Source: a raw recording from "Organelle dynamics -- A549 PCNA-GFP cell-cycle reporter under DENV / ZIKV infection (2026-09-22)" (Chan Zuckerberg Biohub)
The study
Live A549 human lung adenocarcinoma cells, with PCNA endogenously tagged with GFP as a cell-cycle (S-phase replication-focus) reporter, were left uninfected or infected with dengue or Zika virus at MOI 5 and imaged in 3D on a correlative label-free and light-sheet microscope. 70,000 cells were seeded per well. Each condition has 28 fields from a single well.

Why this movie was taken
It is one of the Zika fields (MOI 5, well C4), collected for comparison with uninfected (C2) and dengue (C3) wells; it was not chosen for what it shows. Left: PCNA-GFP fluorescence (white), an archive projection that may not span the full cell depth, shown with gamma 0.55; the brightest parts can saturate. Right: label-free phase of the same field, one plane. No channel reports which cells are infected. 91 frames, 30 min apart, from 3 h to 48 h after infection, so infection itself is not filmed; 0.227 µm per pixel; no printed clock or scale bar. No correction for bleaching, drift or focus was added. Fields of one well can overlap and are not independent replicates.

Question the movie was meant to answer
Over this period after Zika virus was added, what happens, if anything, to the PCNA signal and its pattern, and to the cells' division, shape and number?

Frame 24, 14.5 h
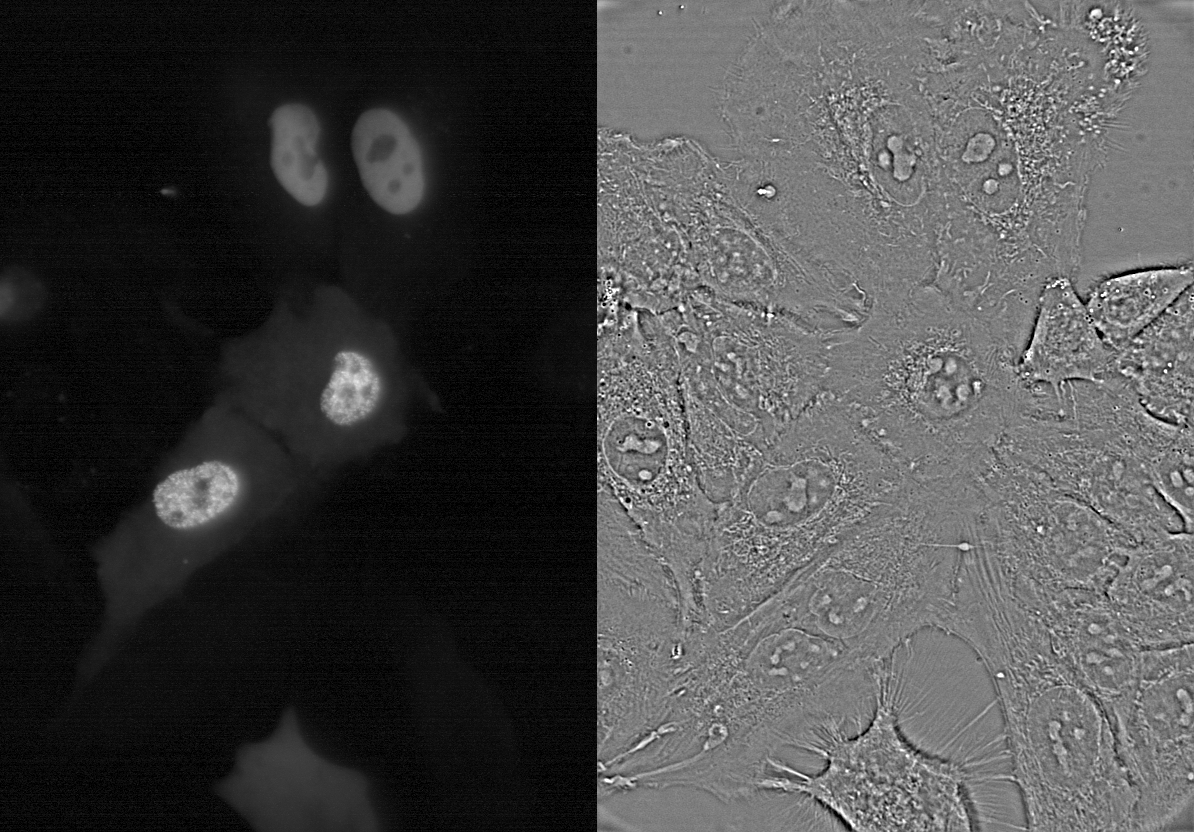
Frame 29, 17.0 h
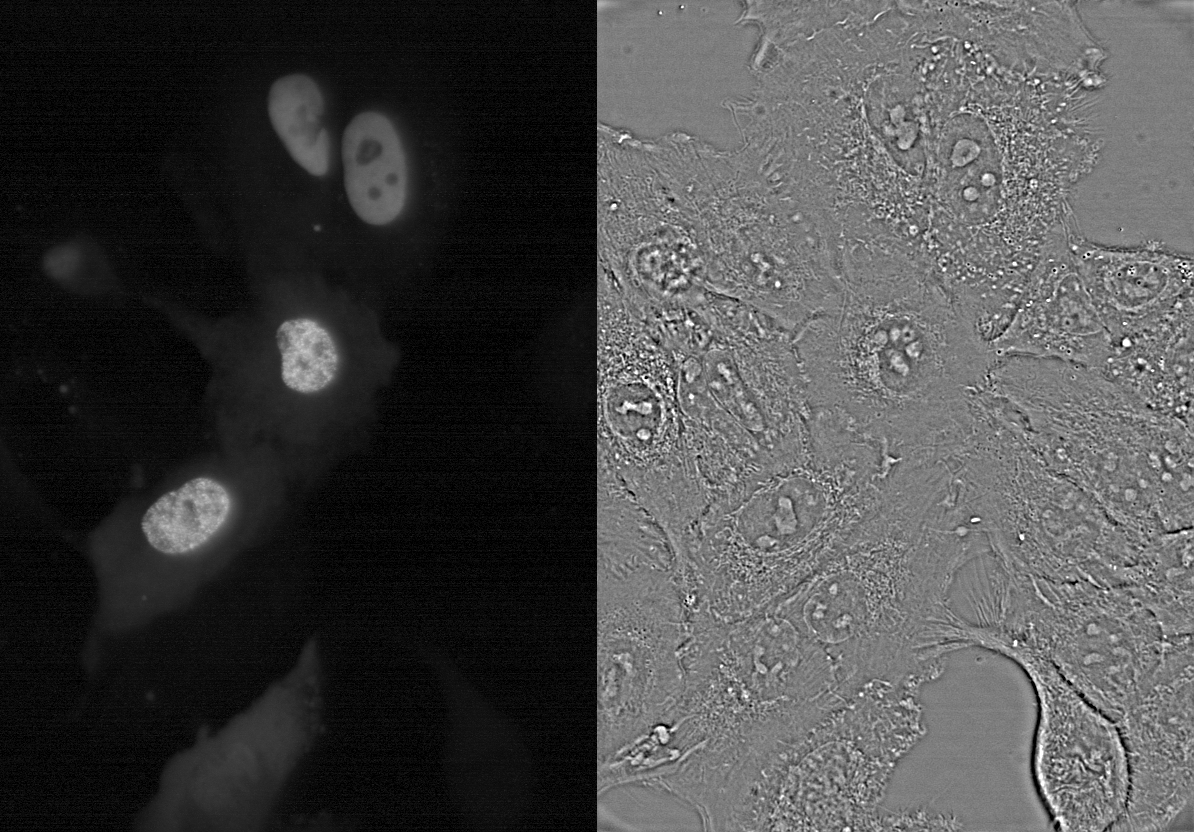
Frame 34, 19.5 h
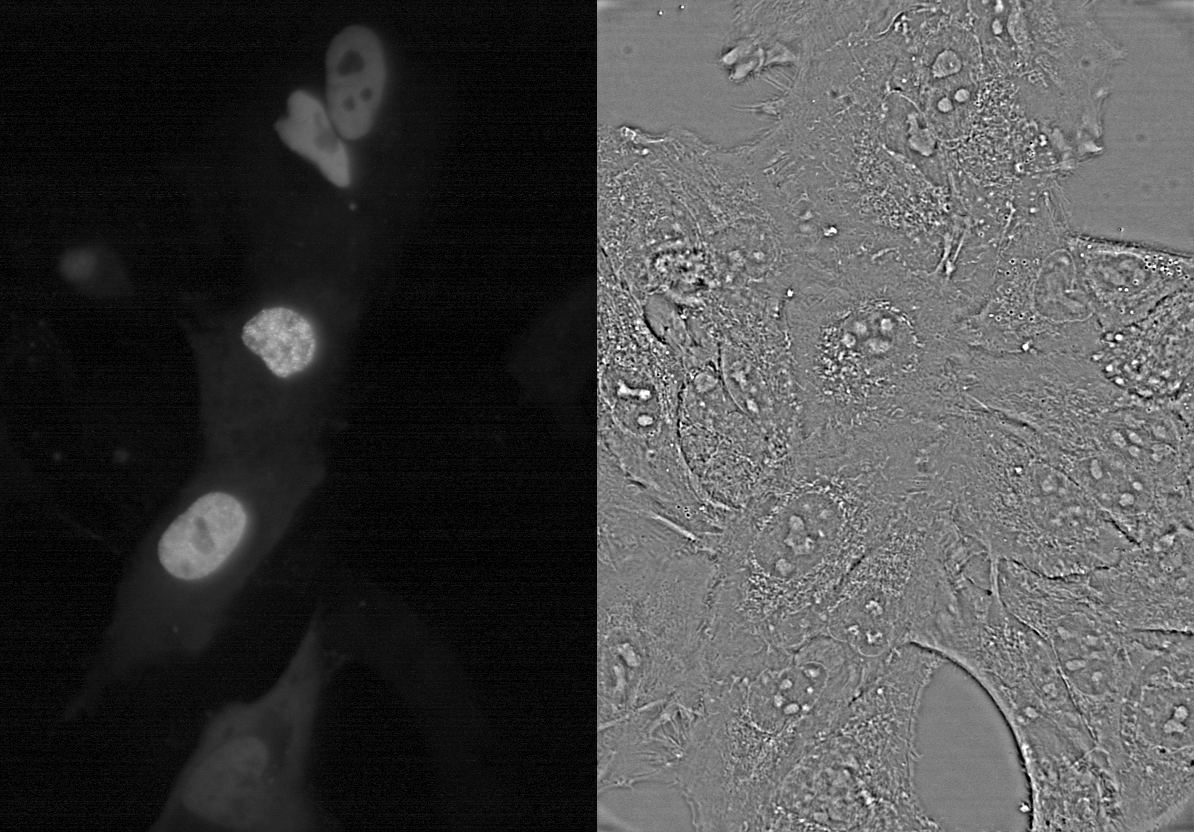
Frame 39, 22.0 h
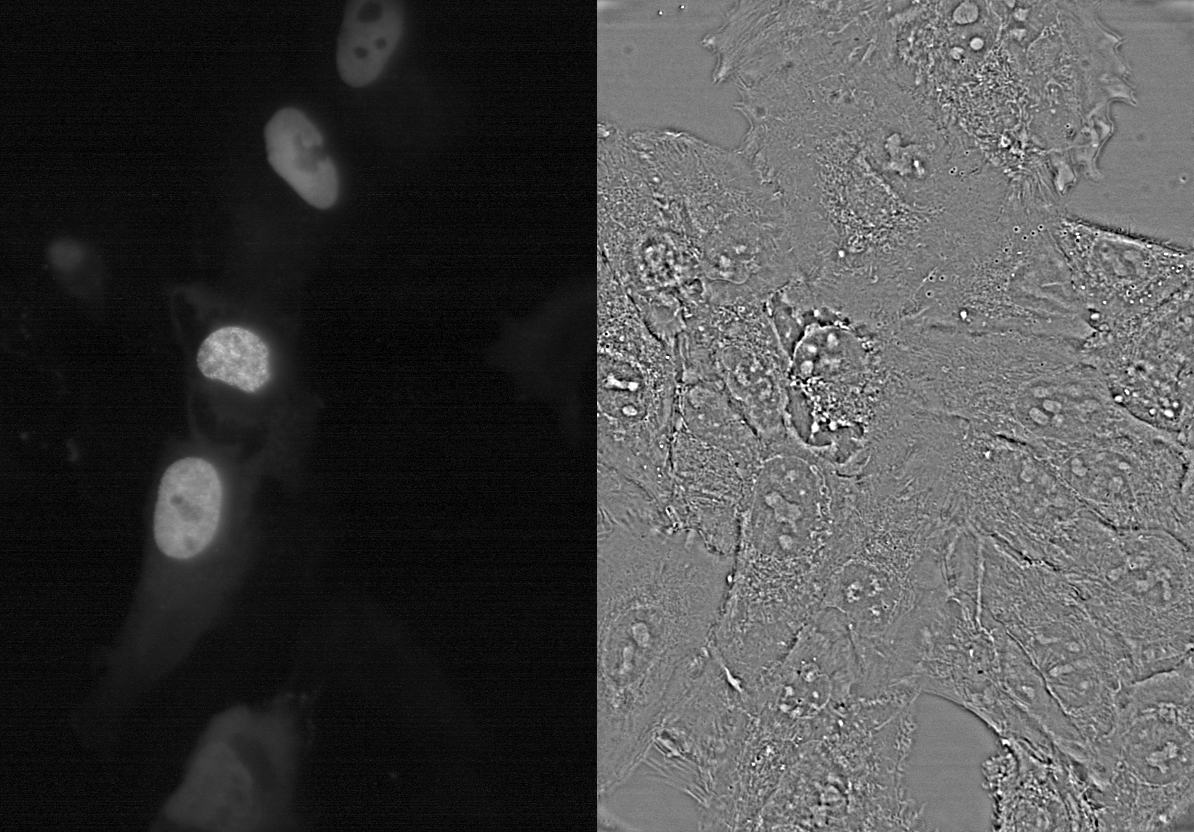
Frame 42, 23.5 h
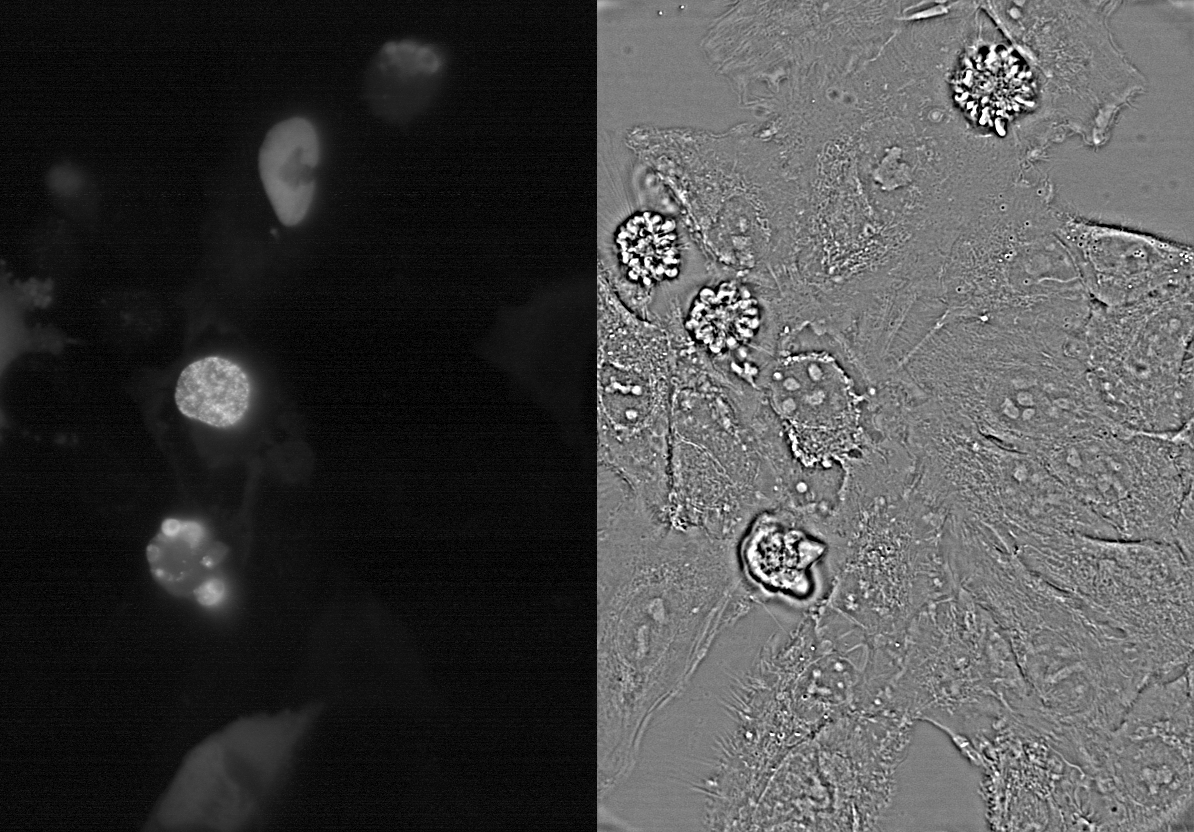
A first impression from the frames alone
One sister loses its replication foci about 6 h into S phase, keeps a large bright nucleus, then undergoes nuclear fragmentation. Seen: both sisters load PCNA foci by 12.5 h. The lower one loses sharp foci at 17.5-18 h without forming late-S clusters, stays faintly mottled and enlarged until 22 h, and breaks into globes by 22.5 h; its sister keeps foci. The notes' uninfected yardstick is 13-17.5 h of foci ending in large clusters. Inference: clamps came off before replication was complete, about 4 h before death. This could be replication catastrophe, checkpoint-driven fork shutdown or loss of S-phase cyclin/CDK activity. Because the sisters share lineage, reporter level and local conditions, they control for each other. Infection of either cell is unmarked.

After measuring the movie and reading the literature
Zika-well cell stops copying DNA, then dies
In a Zika-exposed culture, one cell lost the bright spots that mark DNA copying about six hours after starting, far earlier than any of 16 uninfected cells, and died about four hours later, but only this one of about 10 cells followed there did so fully and nobody knows whether it was infected.

What cannot be tested comes first: this file has no marker of infection, DNA content, DNA synthesis or damage, so the cause is open.

During S phase PCNA gathers into foci that are fine early and coarse at the end, then vanish abruptly. In three uninfected fields 16 S phases could be followed from onset to end; all 16 took 13.5-18 h and all ended in a surge of contrast from late clusters. Three further onsets did not finish before their tracks ended. The same measurement thus sees both foci and their normal disappearance.

The lower sister in the Zika field departs from this. Foci appeared at 12.5 h, held until 17.5 h, then faded between 18 and 19.5 h to the level of a non-replicating nucleus, with no late clusters. At 6, 7 and 9 h after onset it lies below all 19 control nuclei. By 22.5 h the nucleus had broken into globes in a blebbing cell. Repeated frames, defocus and bleaching do not explain this. The single projection could still hide faint foci; only the z-stack would tell.

Several measurements do not help the reading. Total nuclear PCNA stayed within the control range, and nuclear growth was unusual at 6 h but not at 9 h. The sister is not a healthy control: it kept foci for about a day without late clusters. Death is not specific to replication failure: a nucleus that never showed foci died with the same globes, and one uninfected cell also fragmented.

The full form was seen in 1 of about 10 followable Zika-well S phases against 0 of 16 controls, not a significant difference. Three others, including the sister, failed to form late clusters, but the two in another field are weak: one stayed in the normal range until 10 h and lost total signal, the other was dim and overlapped a neighbour. About six ended normally. No claim about Zika-infected cells in general follows.

The leading explanation is arrested replication in a failing, possibly infected cell. Zika activates eIF2alpha phosphorylation in A549 from 16 h and lowers protein synthesis by 24 h; that response slows forks within an hour (the nearest paper opened). Against it, an abstract reports translation arrest with DENV4 but not Zika. Nucleotide loss or DNA damage is a real rival, as is pre-apoptotic shutdown. What is new is one live trace, not a mechanism. No paper accompanies the record. EdU, viral antigen, phospho-eIF2alpha and gammaH2AX, and counts over all 28 fields per condition, would decide.

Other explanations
1. Checkpoint, fork collapse or dNTP loss (about 25%). For: hydroxyurea dissolves PCNA foci within minutes (PMC11765805); Zika damages DNA in progenitors. Against: no ATM/ATR/Chk activation there (PMC9093132). Nothing here measures damage.
2. Pre-apoptotic shutdown stops replication (about 20%). For: death follows in 3-4.5 h. Against: phase image unremarkable until 22 h. A C4_0150 nucleus that never showed foci dies with the same globes, so death needs no S-phase defect.
3. Sporadic or light-induced failure unrelated to virus (about 15%). For: n = 1, one well per condition, and a cell in uninfected C2_0112 also breaks into small nuclear globes, apparently after rounding. Against: 0 of 16 completed control S phases lost foci early.
4. S phase completed early, late pattern missed (about 7%). For: end state looks like post-S. Against: 6-6.5 h v 13.5-18 h; 30-min sampling.
5. Focus, bleaching or projection (about 7%). Against: edge sharpness, constant total, sister's foci in the same frames. Not excluded: foci outside or below the contrast of the projection.
Loss of S-phase cyclin/CDK activity, which the reader proposed, is also untested.

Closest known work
Nearest: PMC7366693 (opened): integrated stress response or cycloheximide slows forks and EdU uptake in U2OS through histone shortage; it discusses virus infection as a trigger. Differs: drugs, no virus, no live PCNA.
PMC8265652 (opened): Zika in A549 activates PERK/eIF2alpha from 16 h and cuts protein synthesis 34% at 24 h, 64% at 48 h. Differs: replication not measured.
PMC9093132 (opened): Zika in neural progenitors, DNA damage without Chk1/Chk2 activation, mitotic catastrophe. Differs: cell type, death by unscheduled mitosis.
PMC11765805 (opened): hydroxyurea dissolves live PCNA foci into the free pool. Differs: drug, minutes.
PMC10653888 (abstract only): eIF2alpha phosphorylation at 24 h in dengue and Zika, translation arrest only with DENV4.
PMC3447815 (abstract only): early/mid/late S patterns of live PCNA.
Left as new: one live single-cell trace of early focus loss in a Zika-exposed culture.

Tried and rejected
PCNA plateau as a sign of translation shutoff: within control range.
Nuclear swelling as distinctive: outside the control 10-90% range at 6 h, inside at 9 h.
Focus loss as the cause of death: a nucleus without foci dies alike.
Sister as a healthy control: about 24 h of foci, no late clusters, coarser phase texture from about 20.5 h.
C4_0150 nuclei as clean repeats: #4 stays within control range from 6 to 10 h after onset, drops below the control minimum only at 12 h (0.116 v 0.124), never reaches baseline (about 0.09), and its PCNA total falls from about 459k to 257k, so bleaching, protein loss or focus could contribute; B has weak contrast from the start (below the control minimum by 2 h) and then overlaps another nucleus. Edge sharpness was not tested in either, nor in the main upper sister after 23 h.
Focus drift and bleaching in the lower sister: tested, not supported.
A check returned nothing; rerun in checks.

